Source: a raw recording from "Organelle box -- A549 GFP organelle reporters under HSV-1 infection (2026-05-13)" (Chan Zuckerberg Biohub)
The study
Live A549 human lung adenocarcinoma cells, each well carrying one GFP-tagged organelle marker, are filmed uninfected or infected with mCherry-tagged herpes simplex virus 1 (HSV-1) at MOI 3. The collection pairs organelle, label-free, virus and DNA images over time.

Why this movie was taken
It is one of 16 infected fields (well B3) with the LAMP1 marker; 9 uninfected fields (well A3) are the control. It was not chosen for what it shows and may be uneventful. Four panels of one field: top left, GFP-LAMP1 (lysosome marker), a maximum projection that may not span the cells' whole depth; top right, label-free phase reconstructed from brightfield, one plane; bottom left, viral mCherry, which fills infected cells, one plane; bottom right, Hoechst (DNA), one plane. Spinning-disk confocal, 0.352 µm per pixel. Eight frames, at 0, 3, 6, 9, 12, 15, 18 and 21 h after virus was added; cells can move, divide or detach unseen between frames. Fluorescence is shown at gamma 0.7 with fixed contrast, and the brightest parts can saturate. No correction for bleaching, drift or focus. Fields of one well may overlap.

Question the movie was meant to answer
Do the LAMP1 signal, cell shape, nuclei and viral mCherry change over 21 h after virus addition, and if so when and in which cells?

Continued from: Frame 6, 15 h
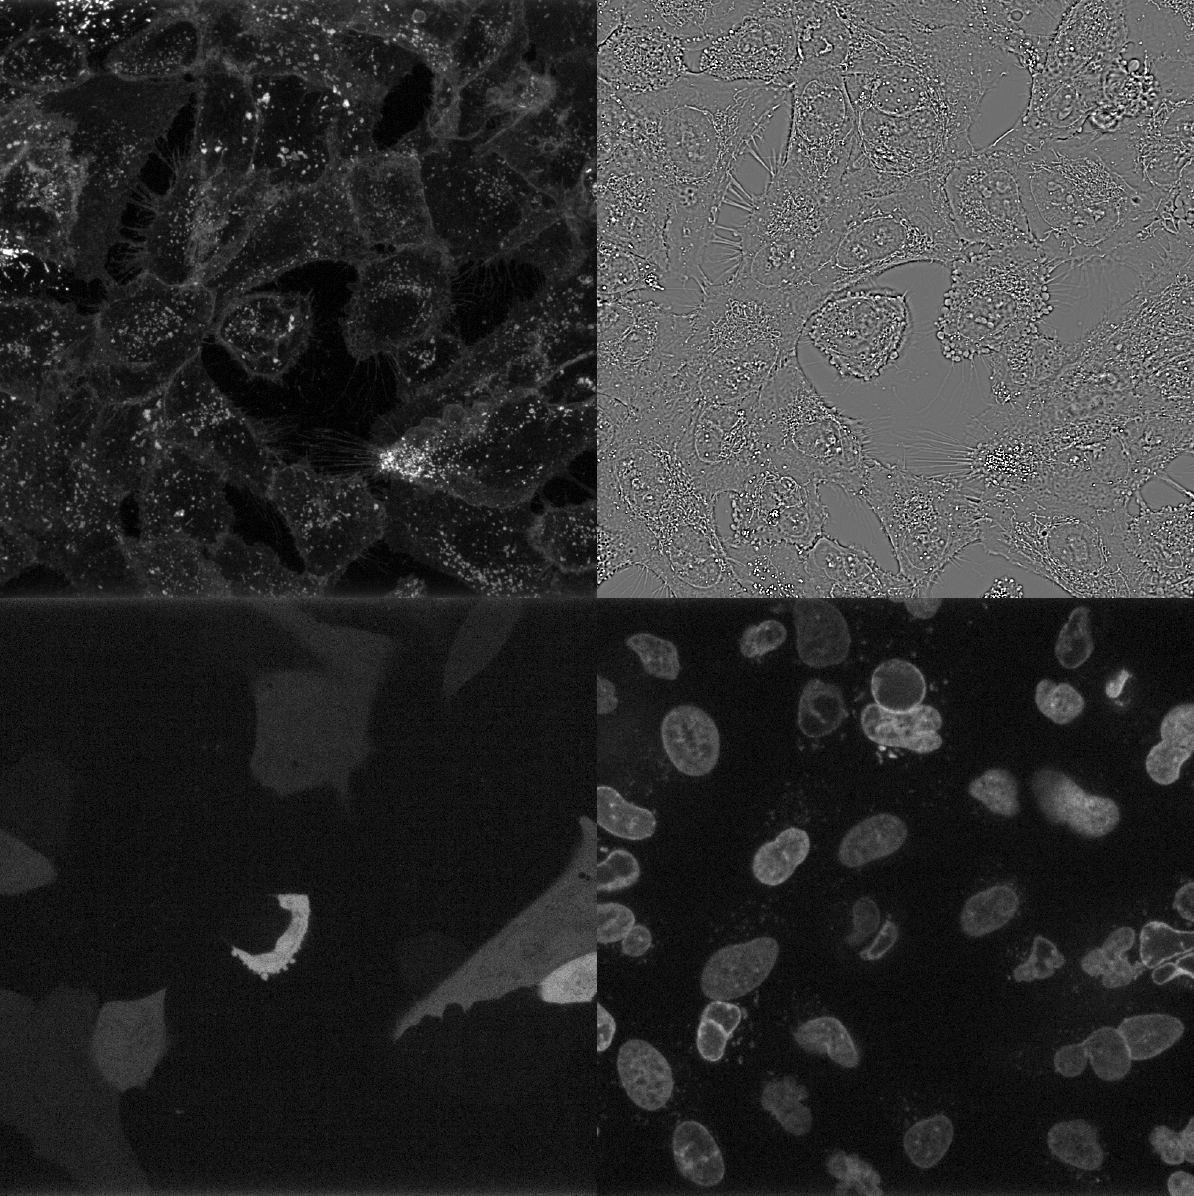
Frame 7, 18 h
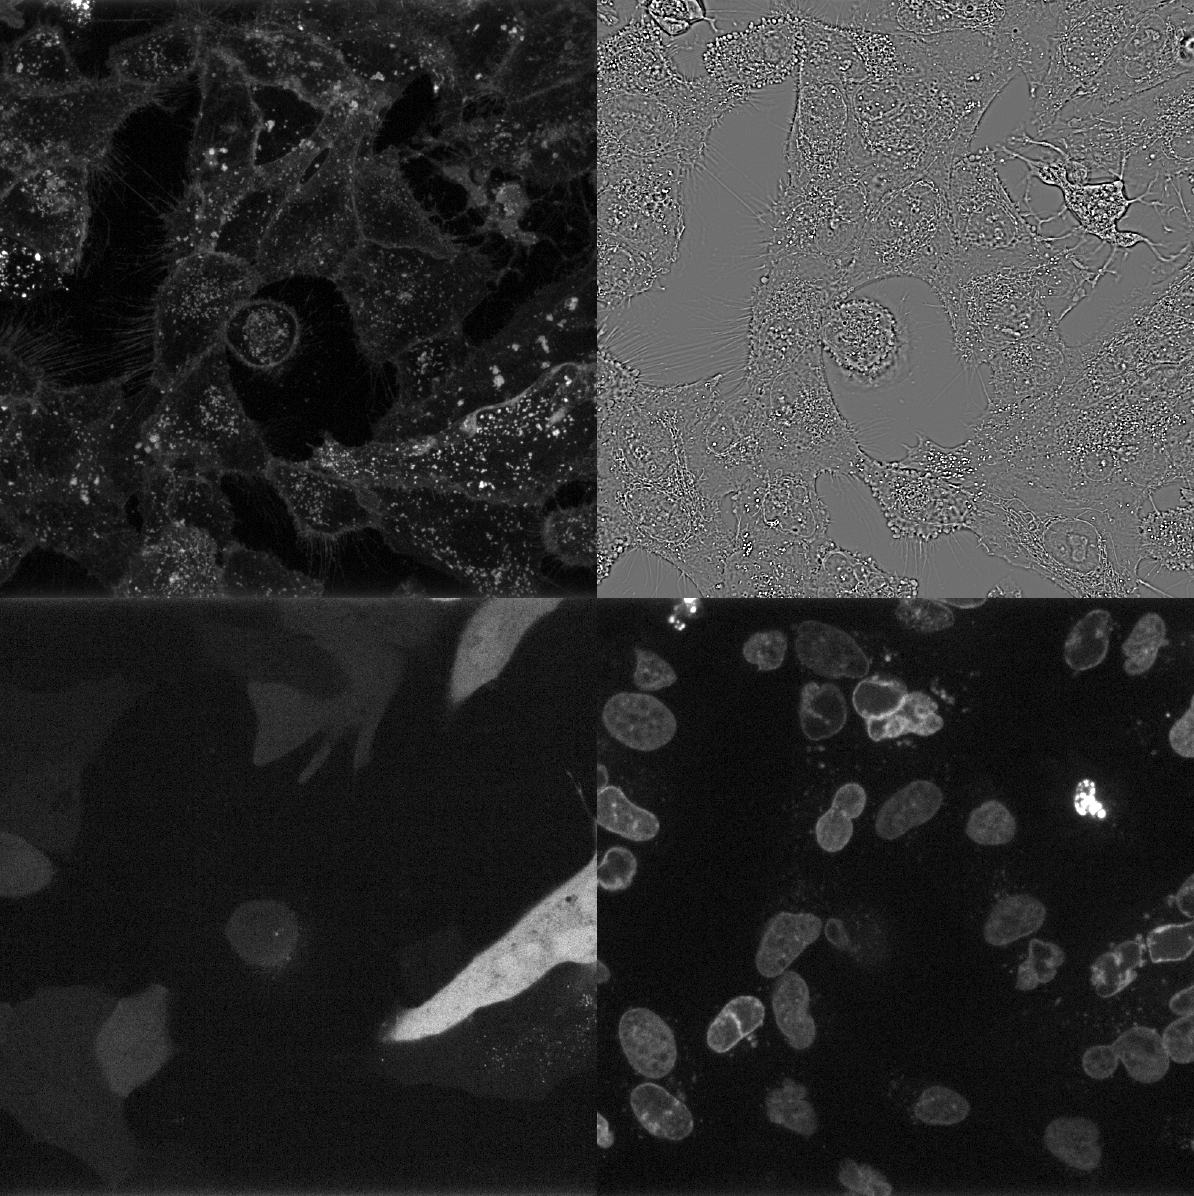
HSV-1 expression has accelerated in a minority of cells. The elongated cell at the right has brightened nearly fourfold in mCherry while staying spread, so new synthesis fits better than contraction. A smaller spindle-shaped cell near the top, barely positive at 15 h, has risen even more steeply. A lobed nucleus in the elongated cell, evenly stained at 15 h, now shows chromatin pushed to the rim, probably as viral replication compartments expand. The brightest patches within this cell coincide with its nuclei, and LAMP1 still outlines its lower border, so fusion with the bright edge cell is not supported; that cell has probably moved out of the field.

Lysosomes change in these strong expressers: the elongated cell's many small LAMP1 puncta have given way to fewer, much larger bodies, suggesting clustering or fusion of lysosomes. Infection may drive this.

The central cell has become a sphere with perinuclear LAMP1 puncta and dim, soft-edged mCherry. Its DNA is also hazy, so the rounded cell probably lies partly outside the single imaging plane, though loss of the bright material is possible.

At the upper right, a cell still spread at 15 h has collapsed onto branching retraction arms, its DNA in intensely bright fragments. Without visible mCherry, apoptosis is likely but infection is unproven.

The LAMP1-rich cell has spread its clustered lysosomes into separate puncta. It now has clear faint mCherry with scattered dots, so it is probably infected. Elsewhere, cells drew apart on both sides of a widening gap crossed by retraction fibres; bare area has nearly doubled to 19%.

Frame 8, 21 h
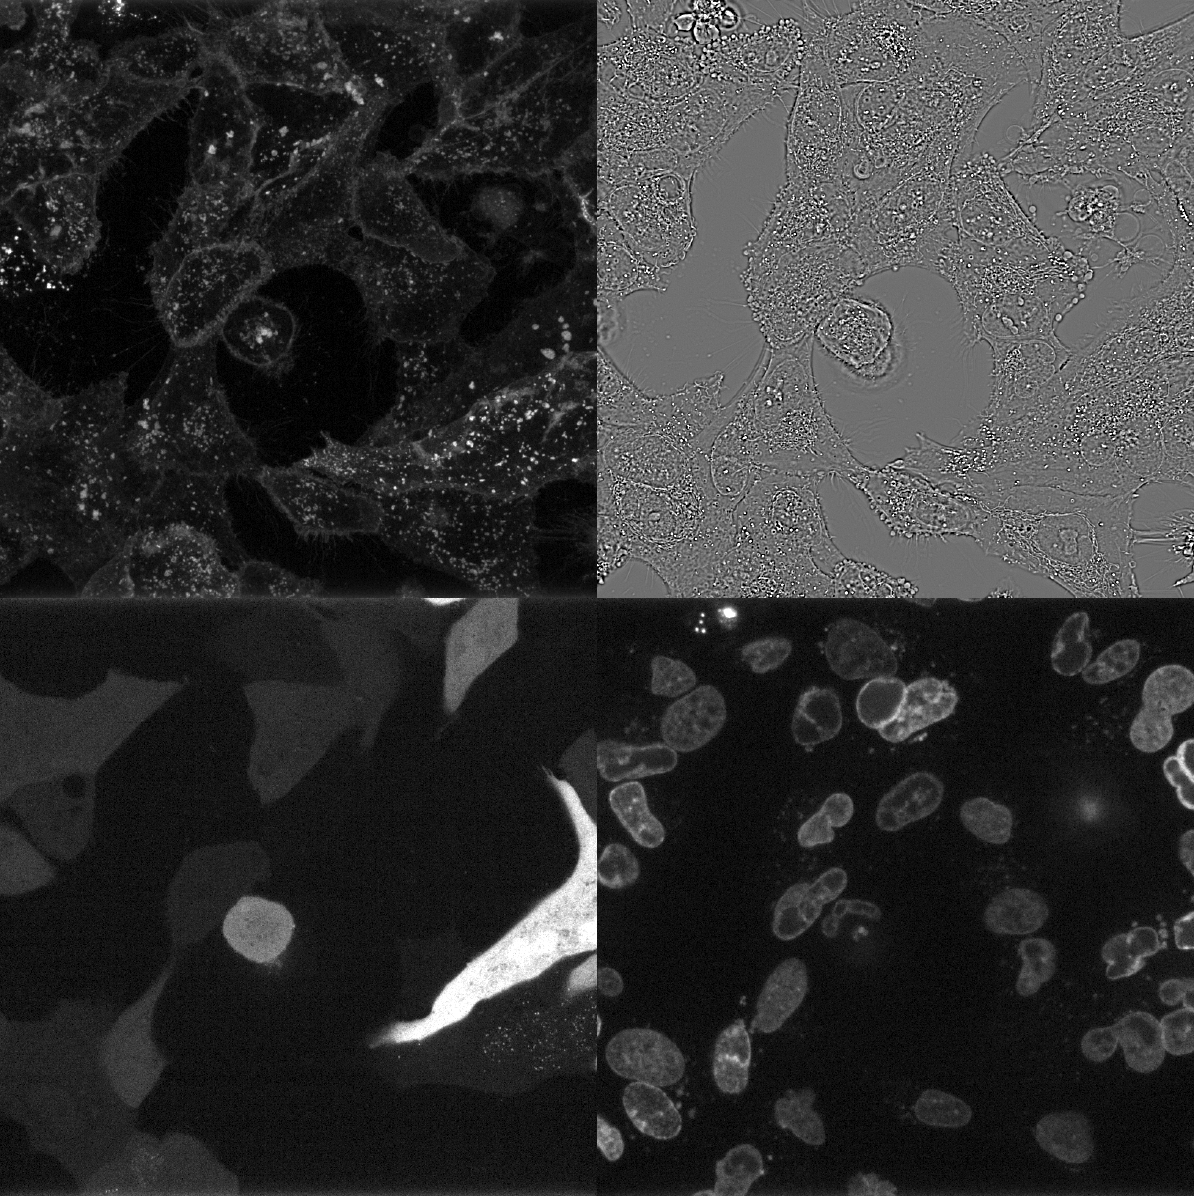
HSV-1 expression is still climbing, but unequally: detectable mCherry now covers about a third of the field, up from about a fifth at 18 h. The elongated cell at the right saturates the mCherry display. It is only slightly narrower and has a thin curved arm, but its visible area has not shrunk, so continued synthesis explains the rise better than contraction. A separate positive cell again lies below it with a clear border between them. Cells at the upper left have brightened, and a cell beside the central sphere has become faintly positive. That cell's nucleus, smooth at 18 h, is now divided into Hoechst-poor compartments by bright strands, so its chromatin has reorganised within three hours of detectable expression. Direct spread or late first expression could explain these additions.

The sphere is much brighter again, its LAMP1 drawn into a compact cluster and its DNA into a curved strip, consistent with continuing cytopathic collapse. Its mCherry edge is also sharper, so part of the gain probably reflects a return to the imaging plane.

The upper-right dying cell has shrunk to a small body, its DNA now a faint blur that has probably left focus.

The brightest cell keeps its few large LAMP1 bodies, whereas some weakly positive cells stay spread with mostly small puncta, so lysosomal coarsening is marked in the strongest expresser but not uniform. Bare area has grown further, to 22%.

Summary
HSV-1 is known to use the host nucleus for transcription and genome replication; here mCherry reports viral expression while LAMP1 marks lysosomes. Through 6 h, the A549 cells migrated and nearly closed their gaps, with no detectable mCherry. By 9 h, retracting cells had opened larger holes crossed by LAMP1-labelled fibres, and one cell had rounded with condensed DNA. Between 9 and 12 h, mCherry rose in about eight cell territories, several with chromatin at the nuclear rim. From 12 to 21 h the positive area grew from about a tenth to a third of the field, but very unequally: an elongated cell saturated the display while others stayed faint or negative, probably reflecting differences in dose, timing or permissiveness, as known from single-cell studies (PMC6570482). The elongated cell's small lysosomes gave way to a few large LAMP1 bodies by 18 h. The central positive cell contracted by 15 h and was spherical by 18 h, its lysosomes later compacted. Other positive cells stayed spread. Bare area reached 22% by 21 h, and at least three cells without visible mCherry died.

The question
Largely yes. Viral mCherry is absent through 9 h, present at 12 h, and brighter in more cells by 21 h; three uninfected fields never show it. Chromatin margination appears from 12 h, in several positive cells and at least one negative cell. The uninfected fields show no such hollow nuclei at any time, though they do have lobed ones, so hollowing points to infection even without mCherry. The sheet opens from under 1% bare area at 6 h to 22% at 21 h, and two other infected fields also open, while uninfected fields fill in, from 24–31% to 1–10%. Infection probably drives this, although opening began before mCherry and the control fields started sparser. Mean LAMP1 signal falls by about a third here and in the controls, so bleaching is the likeliest cause. LAMP1 structures do coarsen: large bodies become commoner in infected cells, most clearly in the brightest cell from 18 h, but not in controls. Fields share one well per condition, so these are not independent replicates.

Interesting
1. Chromatin and mCherry come apart. Two nuclei within one weakly positive territory differ: one is hollow at 12 h, while its neighbour shows clear cavities only by 18 h. An adjacent cell hollows its nucleus from 12 to 21 h with no mCherry at all. Weak or absent mCherry need not mean early or no infection; reporter loss, low expression or delayed expression are possible. Sure of the differences, less of shared cytoplasm. Test with a membrane dye and ICP8 staining for replication compartments.

2. The LAMP1-rich cell beside the brightest cell contains mCherry dots at 18 and 21 h. They coincide with LAMP1 puncta no more than chance predicts, which weakens a lysosomal origin, but LAMP1 is a projection and mCherry a single plane. Viral assemblies or engulfed debris in other compartments remain possible. The dots are clear, their identity unknown. Test in matched planes with LAMP1 and capsid staining, with and without uptake inhibitors.

3. Cells died without visible mCherry (9–12 h, 15 h and 18–21 h); one was still well spread three hours before collapse. Abortive infection, bystander death or ordinary turnover are possible, and uninfected fields also contain condensed bright DNA bodies. I am fairly sure of death, unsure of cause. Compare death rates with controls and stain for ICP4 and cleaved caspase-3.

